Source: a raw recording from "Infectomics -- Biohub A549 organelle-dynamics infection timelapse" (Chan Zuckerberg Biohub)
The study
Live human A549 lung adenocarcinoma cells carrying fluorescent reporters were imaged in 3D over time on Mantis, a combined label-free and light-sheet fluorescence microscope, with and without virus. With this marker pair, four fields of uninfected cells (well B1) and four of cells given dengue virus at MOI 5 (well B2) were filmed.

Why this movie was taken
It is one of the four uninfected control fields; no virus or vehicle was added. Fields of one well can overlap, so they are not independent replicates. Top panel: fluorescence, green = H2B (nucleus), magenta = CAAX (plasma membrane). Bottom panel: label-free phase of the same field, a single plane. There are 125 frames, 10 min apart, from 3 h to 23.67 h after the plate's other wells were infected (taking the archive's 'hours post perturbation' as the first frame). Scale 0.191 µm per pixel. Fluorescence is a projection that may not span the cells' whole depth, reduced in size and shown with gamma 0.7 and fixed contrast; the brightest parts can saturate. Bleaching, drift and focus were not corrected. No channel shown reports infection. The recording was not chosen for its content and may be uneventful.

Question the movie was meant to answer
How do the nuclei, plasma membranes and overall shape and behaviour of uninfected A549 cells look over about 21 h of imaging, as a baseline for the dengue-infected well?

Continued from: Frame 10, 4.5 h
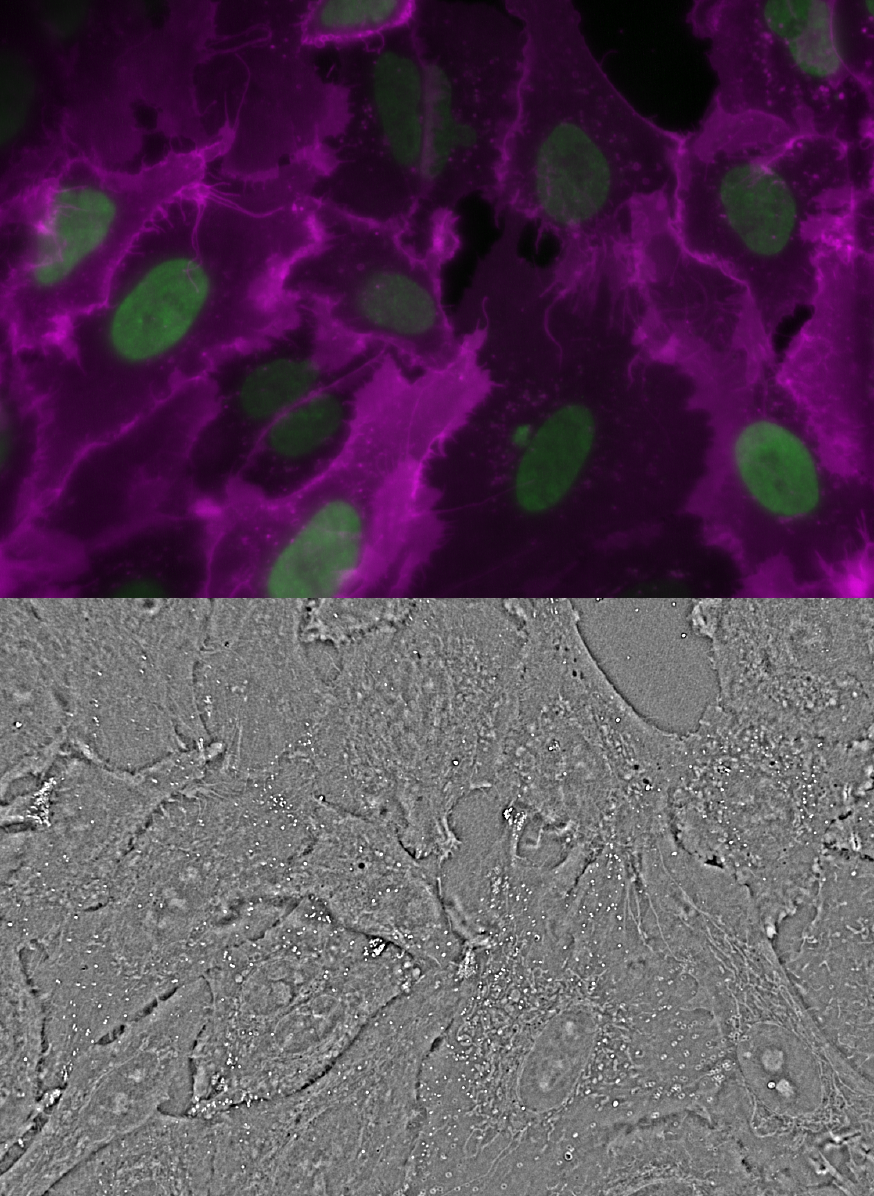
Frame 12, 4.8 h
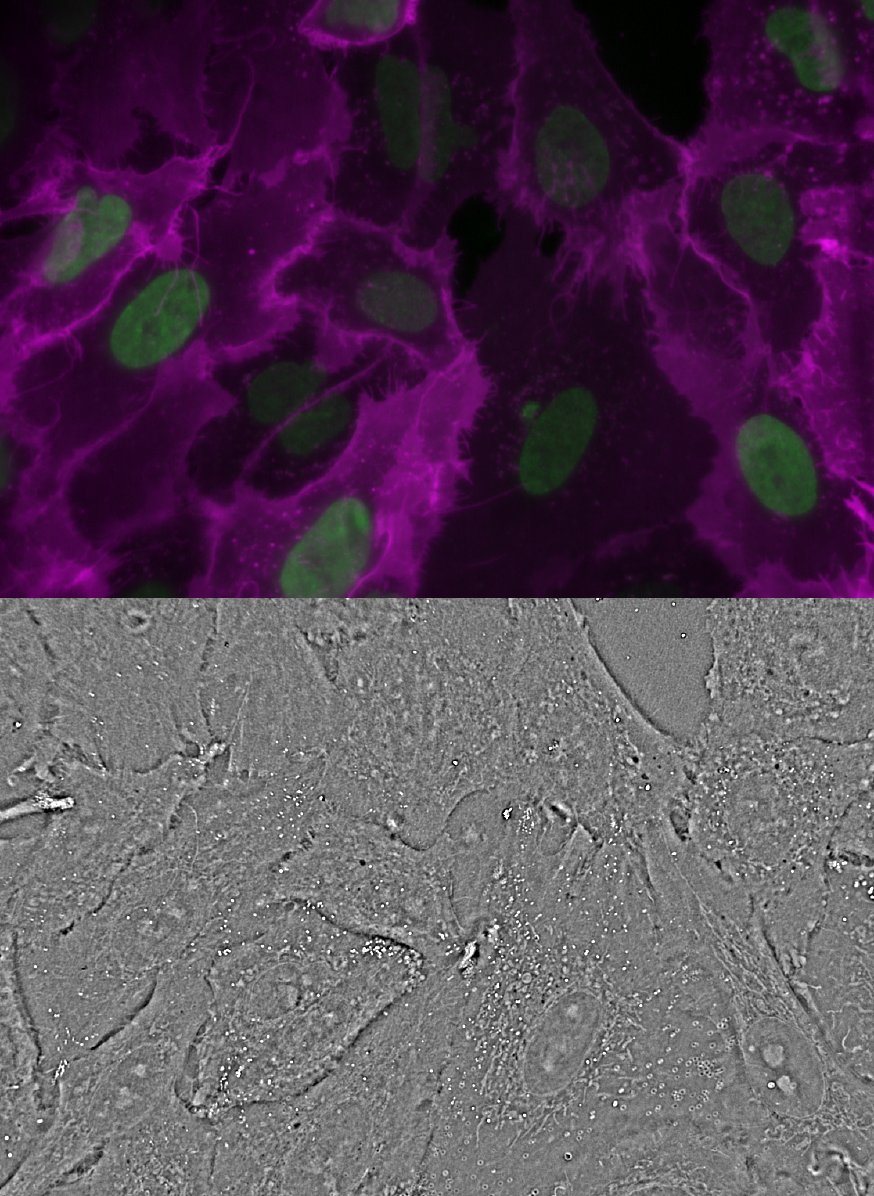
The cell left of the brightly H2B-positive oval nucleus is still working over its neighbour, but its edge changes form. At 4.7 h a rounded, CAAX-bright lobe pushes out beside that nucleus; by 4.8 h it has shrunk to a small node with fine strands lying across the nucleus. These strands could now be retraction fibres left by the lobe as well as surviving filopodia. The cell's own nucleus moves slightly further toward its neighbour and looks notched, perhaps deformed by the movement, although sharper focus could simply reveal existing lobes.

The strongly CAAX-positive cell briefly sends spikes from its front, then loses most of them. The ruffle in the smaller gap has gone by 4.7 h, yet the gap is smaller again at 4.8 h. A separate slit beside the right-hand cells closes as lamellae spread across it.

The elongated nucleus and its knobbly H2B body shift together toward the smaller gap, consistent with both lying in one cell. No mitosis or death appears.

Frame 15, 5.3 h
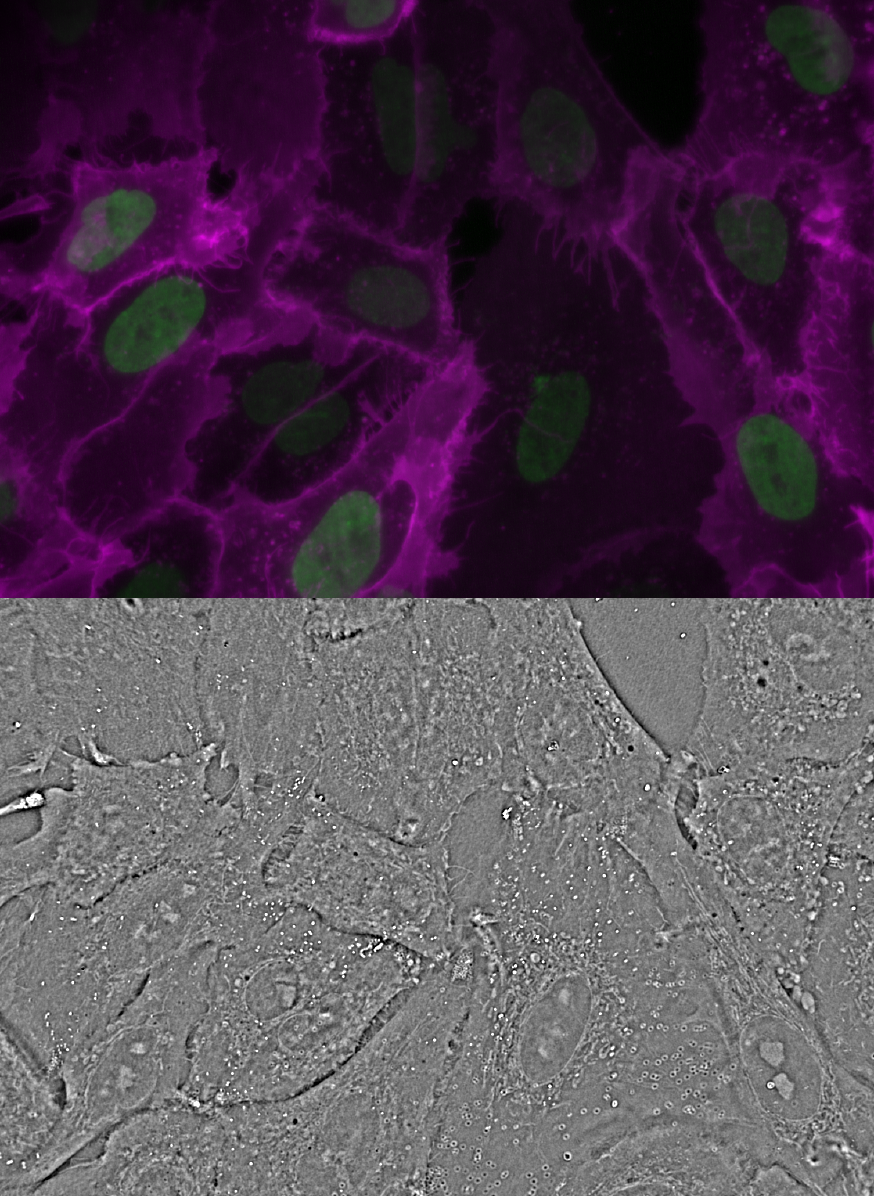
The cell left of the brightly H2B-positive oval nucleus now carries its body forward. Its nucleus advances by roughly a quarter of its length relative to neighbours, and bare openings appear behind it in phase and CAAX, so front advance and rear release are probably coupled. At its front, the small node frays into strands around a widening slit, then by 5.3 h rebuilds as a broad, convoluted ruffle. The strands over the neighbour's nucleus are mostly lost, while the nuclear notch becomes shallower, consistent with reversible deformation or a changed view.

The cell with the round-oval nucleus continues toward the large gap, leaving long rear spikes. The strongly CAAX-positive cell's nucleus shifts toward its front as a CAAX-poor crescent opens beside it, perhaps a fold or thinning overlap. An opening at the outer margin of the cells with the lower paired nuclei widens, then closes by 5.3 h.

The knobbly H2B body now abuts or overlaps its elongated nucleus; projection cannot show fusion. No mitosis or death appears.

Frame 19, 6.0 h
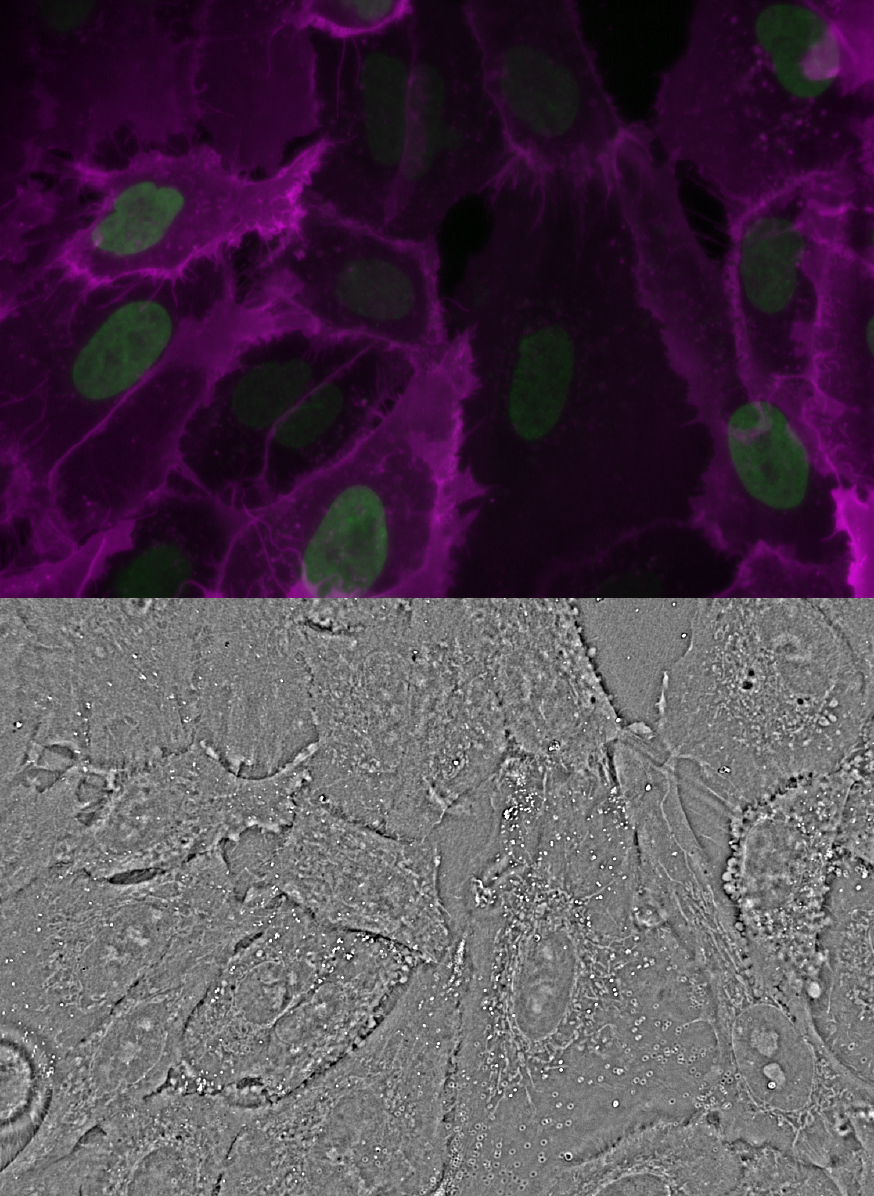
Retraction now dominates one cell at the right: the one above the nucleus with two large nucleoli. Its body contracts away from the large gap's lower corner, and its nucleus shifts with it. From 5.7 h a new opening appears there, crossed by straight strands in phase and CAAX that are probably retraction fibres. By 5.8 h phase shows a compact cell with a beaded margin, perhaps small blebs from cortical contraction. Its chromatin stays uncondensed, so neither mitosis nor apoptosis can be called.

At the left edge another cell rounds up completely between 5.3 and 5.8 h, giving a thick refractile rim in phase, while its H2B signal vanishes from the visible part. So fast and full a rounding suits mitotic entry, but most of the cell lies outside the field and no chromosomes are resolved.

The cell left of the brightly H2B-positive oval nucleus converts its ruffle into a pointed, spiky front and carries its nucleus forward, with the nuclear cleft clear again. The bright oval nucleus moves the opposite way, so these cells slide past one another. The cells with the round-oval and elongated nuclei both continue toward their gaps.

The strongly CAAX-positive cell's crescent closes by 5.7 h, and curled hairs then cross its nucleus. The knobbly H2B body shrinks to a shoulder on its nucleus; fusion and overlap cannot be told apart.

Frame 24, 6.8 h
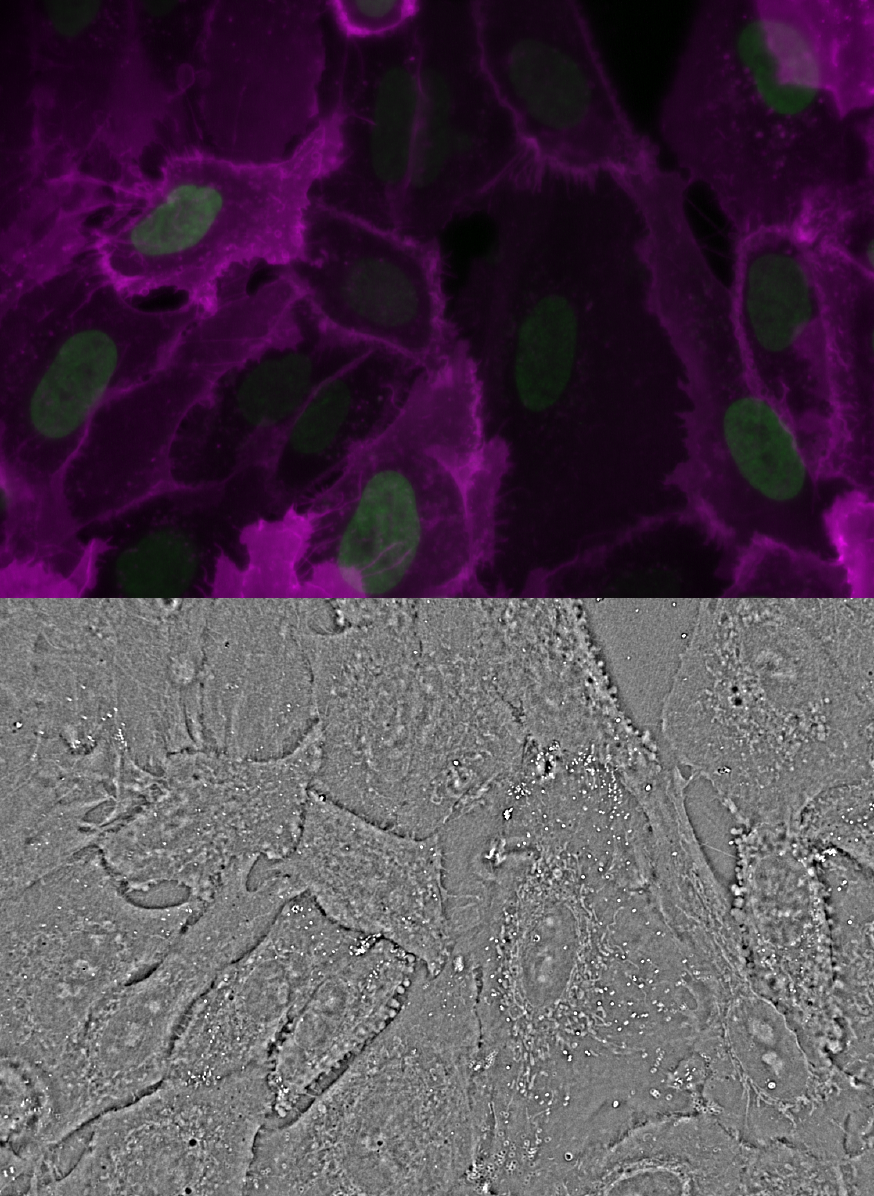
The cells keep sliding past and over one another. The cell with the cleft nucleus carries its body farther toward its spiky front, while the bright oval nucleus beside it moves steadily the opposite way. From about 6.2 h, openings form along the border between them and persist, probably where their overlap pulls apart. The strongly CAAX-positive cell also advances, its nucleus and front shifting together.

The rounded cell at the left edge shows a small, compact H2B mass at 6.2 h that becomes a small disc by 6.3 h, and its body flattens through 6.8 h. Rounding and respreading within about an hour and a half, with a small compact H2B body in between, is what a dividing cell would show. It is the best candidate for mitosis so far, but no metaphase plate or sister nucleus is seen at the cut-off edge.

Two CAAX-bright cells push in from outside the field. One spreads a ragged lamella over the strongly CAAX-positive cell, reaching its nucleus; the other covers more of the upper right nucleus.

The lower paired nuclei, which touched at 6.0 h, now lie apart on either side of the CAAX border between them, which confirms two overlapping cells rather than one binucleate cell.

The contracted cell at the right stays compact and beaded, but its chromatin remains uncondensed. This weakens imminent mitosis or apoptosis there and favours migratory contraction.

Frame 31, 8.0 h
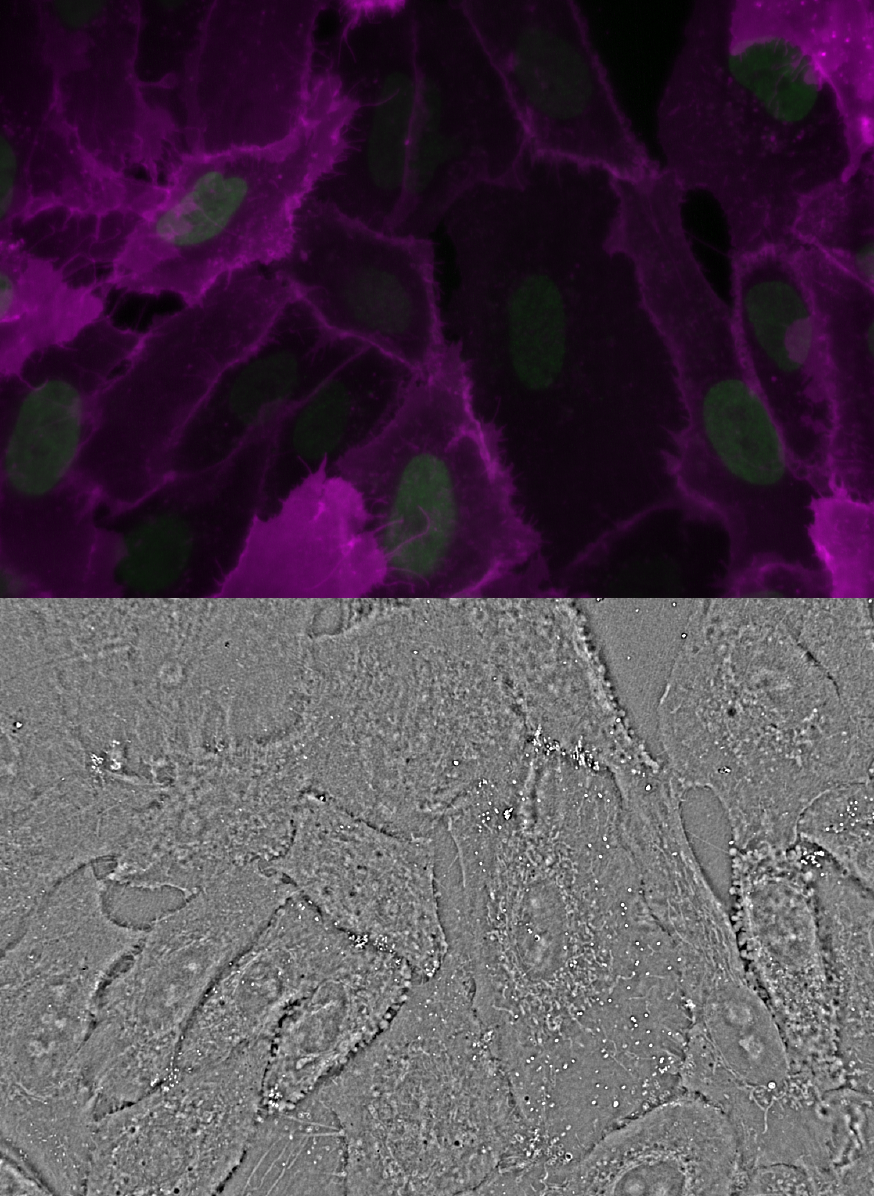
The cells at the lower left now migrate in file, each sliding against or over the next. The strongly CAAX-positive cell keeps advancing, its nucleus shifting by roughly a third of its length as its spiky front moves ahead. The CAAX-bright cell behind it spreads from a small jagged tongue into a broad lobe, with curled hairs, probably filopodia, lying across that nucleus.

The cleft-nucleus cell also moves forward, and by 7.8 h the membrane at its rear is perforated into fine branching strands. Strands likewise cross the widened opening beside the bright oval nucleus, which travels the other way by about half its length, so this pair is probably peeling apart at residual adhesions. The second opening there closes, so gaps can reseal.

Another CAAX-bright cell enters from the left edge by 7.8 h. At the upper right, the overlying lamella withdraws, uncovering much of the nucleus, so that overlap was reversible. The smaller gap narrows to a slit. No mitosis or death appears, and the beaded cell remains compact.

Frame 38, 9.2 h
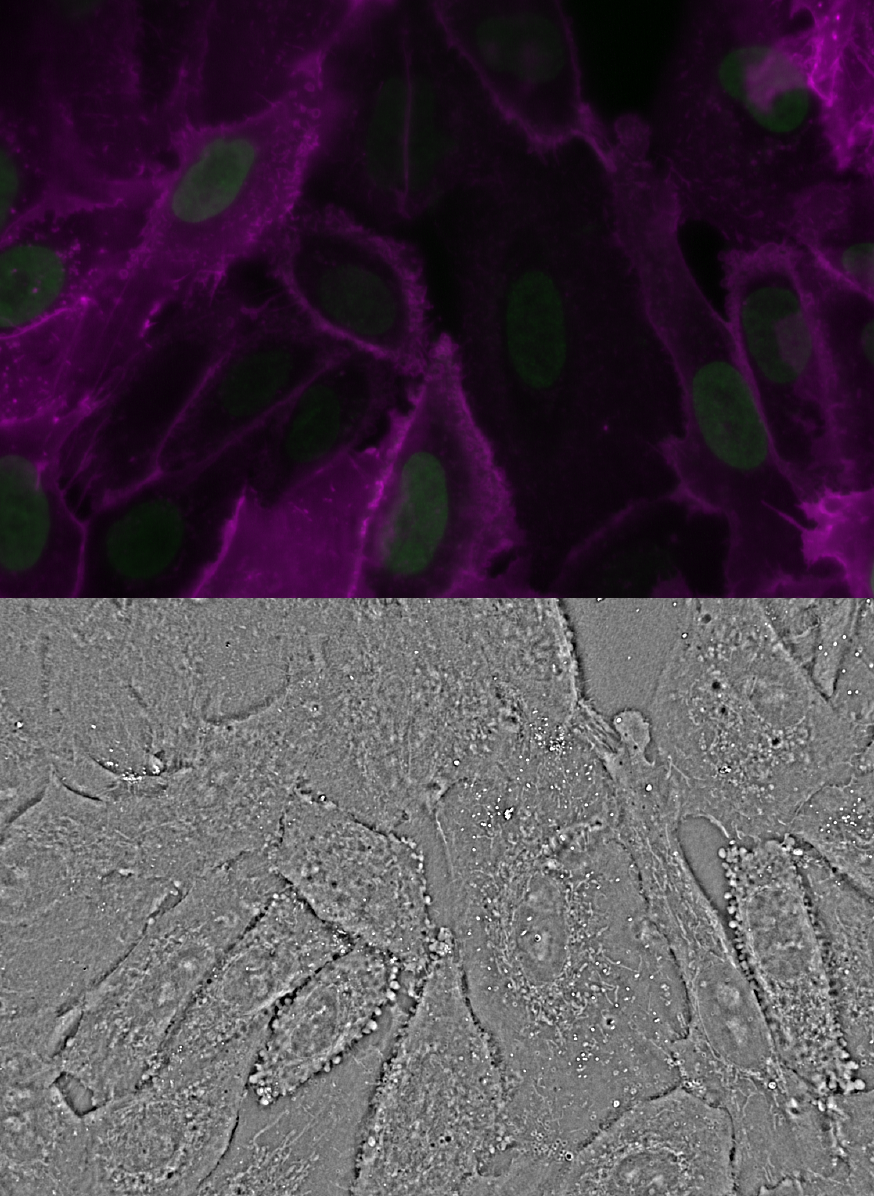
Long-reaching lamellae are closing some openings while several cells contract. The CAAX-bright cell entering from the left brings its nucleus into view and spreads over the opening beside the bright oval nucleus. That opening shrinks to a pocket and is covered by 9.2 h, while the oval nucleus shifts farther toward the field edge. After 8.7 h the broad lobe turns into dimmer strands and ruffles, suggesting thinning or partial withdrawal, although 9.2 h is also softer in focus.

The strongly CAAX-positive cell narrows into a wedge. A bare slit opens along its side by 8.7 h, then its CAAX-bright follower extends a lamella into that space. The hairs over its nucleus are gone. The cleft nucleus becomes a smooth oval, favouring reversible deformation or a changed view over a fixed lobe.

Beaded margins now mark several central cells as well as the compact one at the right, probably reflecting cortical contraction or small blebs. At the large gap, a rounded lobe appears at an elongated cell's tip. Chromatin stays uncondensed throughout.

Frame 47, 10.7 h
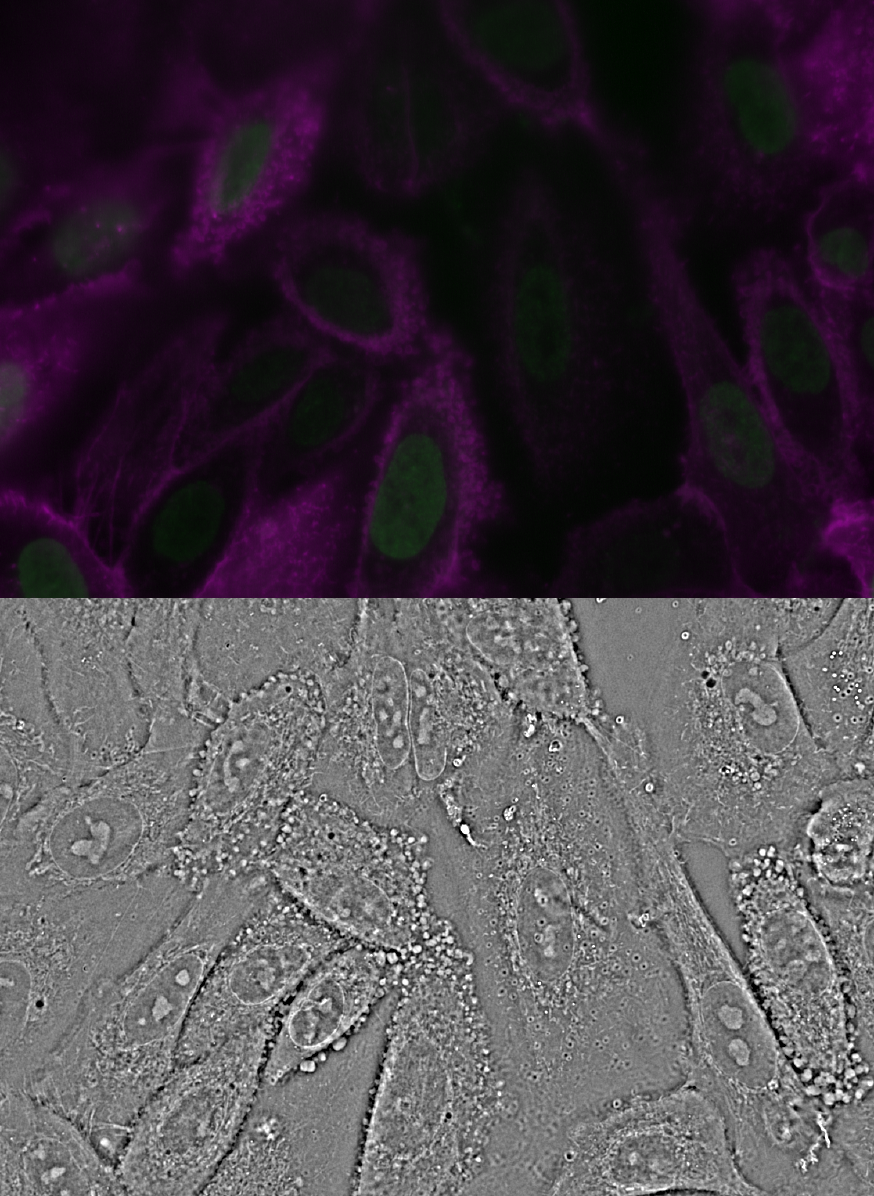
Contraction is spreading among these uninfected cells. The CAAX-positive cell at the upper left pulls its long, spread edges into a compact spindle, beading first at its lower end and by 10.7 h around its whole margin. The wedge-shaped cell, the cells clustered against it and the one beside the upper part of the large gap also gain more beads in phase. These are probably cortical blebs or retraction residues; the cause, including imaging stress, is unknown. The phase plane has also shifted, making nucleoli clearer and perhaps beads more visible.

At the right edge, a cell rounds up between 10.3 and 10.7 h around a small nucleus with a CAAX-bright rim. This could be mitotic rounding, detachment or early death, but no chromosomes are resolved.

Migration continues: a nucleus moves in from the left, while a CAAX-bright cell follows below with a broad lamella, its edge sharp at 10.0–10.3 h. The membrane over the upper-right nucleus withdraws by 10.0 h, another reversible overlap.

